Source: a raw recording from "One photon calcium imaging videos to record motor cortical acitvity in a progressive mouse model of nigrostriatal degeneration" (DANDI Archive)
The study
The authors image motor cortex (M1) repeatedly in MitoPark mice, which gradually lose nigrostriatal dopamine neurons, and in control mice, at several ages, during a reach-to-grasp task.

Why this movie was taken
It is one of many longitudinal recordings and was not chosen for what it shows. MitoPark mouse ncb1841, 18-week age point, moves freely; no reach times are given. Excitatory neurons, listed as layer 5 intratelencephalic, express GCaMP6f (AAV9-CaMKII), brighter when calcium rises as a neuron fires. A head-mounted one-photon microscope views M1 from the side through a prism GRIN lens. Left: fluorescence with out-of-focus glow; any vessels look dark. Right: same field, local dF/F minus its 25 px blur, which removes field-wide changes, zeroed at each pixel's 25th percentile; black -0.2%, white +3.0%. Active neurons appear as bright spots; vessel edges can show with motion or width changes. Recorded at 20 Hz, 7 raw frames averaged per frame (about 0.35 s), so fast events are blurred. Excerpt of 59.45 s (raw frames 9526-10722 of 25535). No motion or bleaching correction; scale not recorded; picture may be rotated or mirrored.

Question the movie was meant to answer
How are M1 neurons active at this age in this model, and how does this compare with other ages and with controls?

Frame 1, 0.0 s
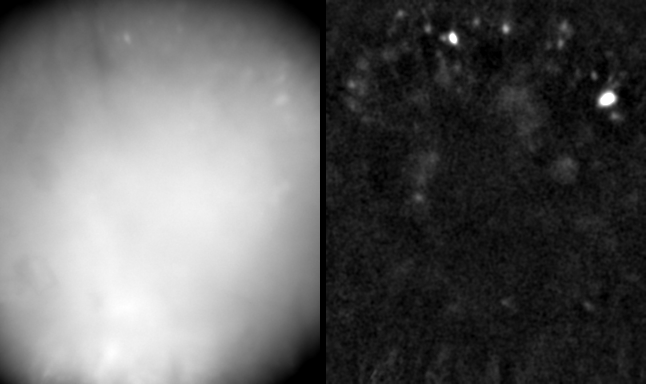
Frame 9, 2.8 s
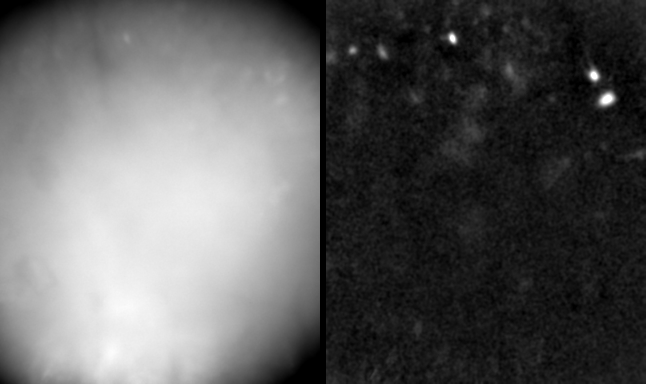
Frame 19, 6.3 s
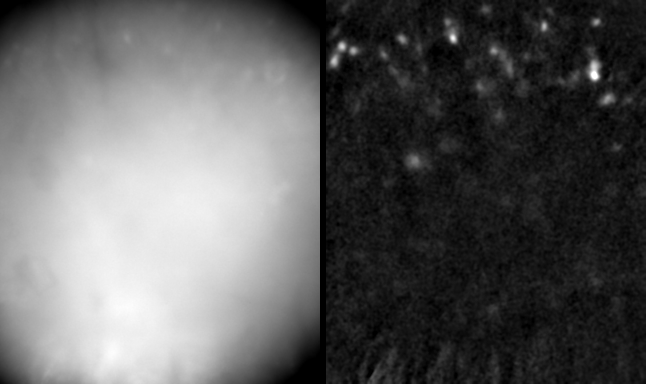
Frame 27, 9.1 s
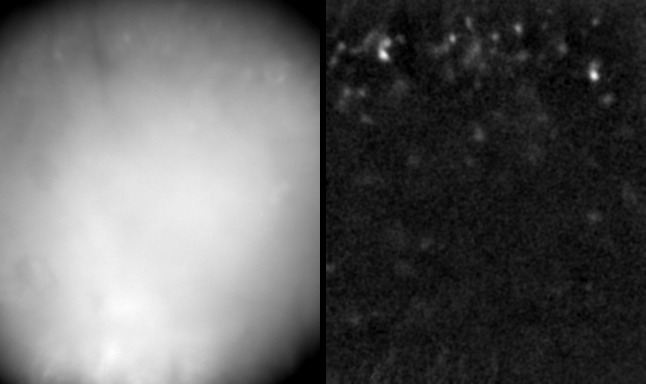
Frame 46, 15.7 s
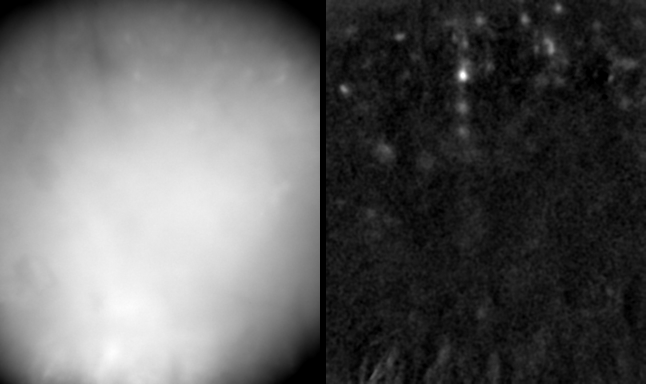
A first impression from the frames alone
The view of this corner seems to switch between slow position or focus states, which could mimic neuronal turnover. Frames: ring-like bodies are clear in fluorescence early (about 3-10 s) and again late (about 50-60 s). Between these, the same corner shows a dark disc in dF/F (about 18-27 s), then a short oblique bright slash (about 32-44 s). The long-lasting pair is visible only in the early and late periods. Inference: its apparent silence of more than 30 s and its re-recruitment may partly reflect tissue drifting out of and back into focus. A true fall in calcium at the disc is a less likely alternative.

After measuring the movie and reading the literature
Corner changes are real brightness changes, not focus
In one corner of a mouse motor-cortex recording, three glowing spots that go dark, two of which return, do so while the picture's position and focus can be the same, so movement does not explain them; a small bright slash there does come from a slow sideways shift of under one pixel.

The first reader asked whether a corner that changes appearance for tens of seconds might be drifting in and out of focus, so that still tissue passes for neurons falling silent and being recruited again. Axial position was never measured directly: the file has no structural channel, focus stack or behaviour video. Within that limit, the appearance is real and the proposed cause is mostly wrong.

Early on an oval cell and the left rim of a ring-shaped body glow. The oval fades and does not return. The rim is lit from 1.1 to 10.9 s, dark for about 40 s, and lit again from about 51 s, with an upper lobe peaking at frame 151. The late 'pair' is therefore two lobes of the ring. The ring's right side is a crescent that is always bright.

Three of three sources go dark at positions where they were lit. Judged by the crescent's outer flank, 54 of 84 mid-period frames match early frames and 66 match late ones; the rim never exceeds 0.26% there, but is at least 2.10% and 0.93% in its partners. Matching blur as well leaves 31 and 38 frames and the same answer. Shifting the lit picture by up to a pixel costs at most 0.46%. Defocus would spread the light, yet the excess within 12 px disappears. The upper lobe's early match is weak; its late match is clear.

Motion does matter. From about 31 to 42 s the picture slides by 0.5-0.9 px, and the slash follows the predicted edge signal (r=0.82; R2 0.89). Eleven of 90 sites have motion R2 above 0.5, and site similarity relates to shift here and in three of five other clips. Behaviour could drive both; this is untested. Two sites lit only during the slide could be axial. Local blur terms follow the ring's state and disagree in sign, but even a 2 px blur would keep 84% of the rim.

Nine of 90 sites are silent for 30 s and return; all nine, this ring included, are dark in some matched frames. Such sites occur in all five other clips, control included.

Could processing produce it? The dark disc's depth depends on the 25th-percentile zero and blur subtraction. The ring and oval are visible in the left panel without either. Averaging seven frames hides fast jitter but not 40 s of darkness. The excerpt cuts off the oval's start and the ring's end, so durations are lower bounds.

False transients from motion in such microscopes are known, and the source study motion-corrected its movies. Firing as the cause, and one soma rather than several cells, are inferences.

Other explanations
A. Slow focus/position states cause the silence and return. FOR: a real slow shift; active-site similarity relates to shift beyond elapsed time in main (partial rho -0.221, null 5% -0.115) and in 3 of 5 others, and to blur in 3 of 5 others but not main; 20 of 90 main sites have motion R2 above their own null, 11 of 90 above 0.5; flank looks sharper when the ring is lit. AGAINST: matched frames (position, and position plus blur), lit-template shift, light loss. Even a real 0.6-0.8 px focus change is too small: a 2 px blur keeps 84-88%. Probability for the three sources about 0.05.

B. Axial movement at 31-41 s brings bodies in at (242,85) and (293,118). FOR: they brighten then (means 1.07%, 0.83%), motion R2 0.66 and 0.63, field +1.4%. AGAINST: predicted lateral effect 0.001 and 0.011% (first-order and underestimated); global focus unchanged. No frame outside this period reaches the same shift, so a matched test is impossible. About 0.2.

C. Calcium fall below baseline at the disc. FOR: about 0.3% below surround in 47-78. AGAINST: the display zero is the 25th percentile and the crescent also dips 0.16% in 47-60. About 0.1.

D. Vessel width or absorption change. Not tested; about 0.03.

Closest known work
Nearest: PMC9265215 (opened, passages): movement in one-photon head-mounted data evokes false transients (152 +/- 32.9 inferred spikes uncorrected vs 118 +/- 44.6 corrected, n=15). Same kind as the slash; the slash adds nothing new beyond one more example.
PMC7318612 (opened, passages): axial shifts of a few microns change bouton brightness during locomotion, larger structures relatively little. Same concern; two-photon, synapses. Here the test is negative for three larger sources.
PMC13252005 (source; opened, passages): same data, motion-corrected before analysis.
PMC9699699 (opened, passages): nucleus-filled neurons and ultralong signals with long GCaMP expression; cell health not tested here.
Left as new: nothing of general interest.

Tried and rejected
- First-order predicted motion amplitude of 0.02% at rim and oval: withdrawn as main evidence. It used the clip-median image, where these cells are mostly dark, and a whole-field shift that underestimates (observed/predicted slope 1.79-4.17 at the slash). Replaced by the lit-template bound of 0.46%. The median 1.7-7.6% in the other movies has the same bias.
- Corner gain as focus index: drops to 0.86 when ring and oval are lit. Corner-fit dx also follows ring state (-0.40 early, +0.35 mid, -0.70 late), so contaminated or against me.
- Crescent blur: tracks ring state (-0.37 in 11-27; -0.50). Left spot disagrees and is contaminated by site (242,85) (+1.38 in 92-115).
- Motion regression: rim 0.22, oval 0.15, both under null medians 0.28 and 0.22; upper lobe 0.30 (null median 0.24, p95 0.38), ring right 0.23 (p95 0.25), ring centre 0.31 (p95 0.35) are above their medians but under p95. Across sites the median R2 exceeds the null p95 in all six movies (0.16 vs 0.15 here).
- Light-loss test in 92-115: ring r12 reads 3,177, but a control disc reads 1,999, so that period is not interpretable.
- Turnover after regressing motion out, main: lag 3 0.74 to 0.61, lag 20 0.03 to -0.05.

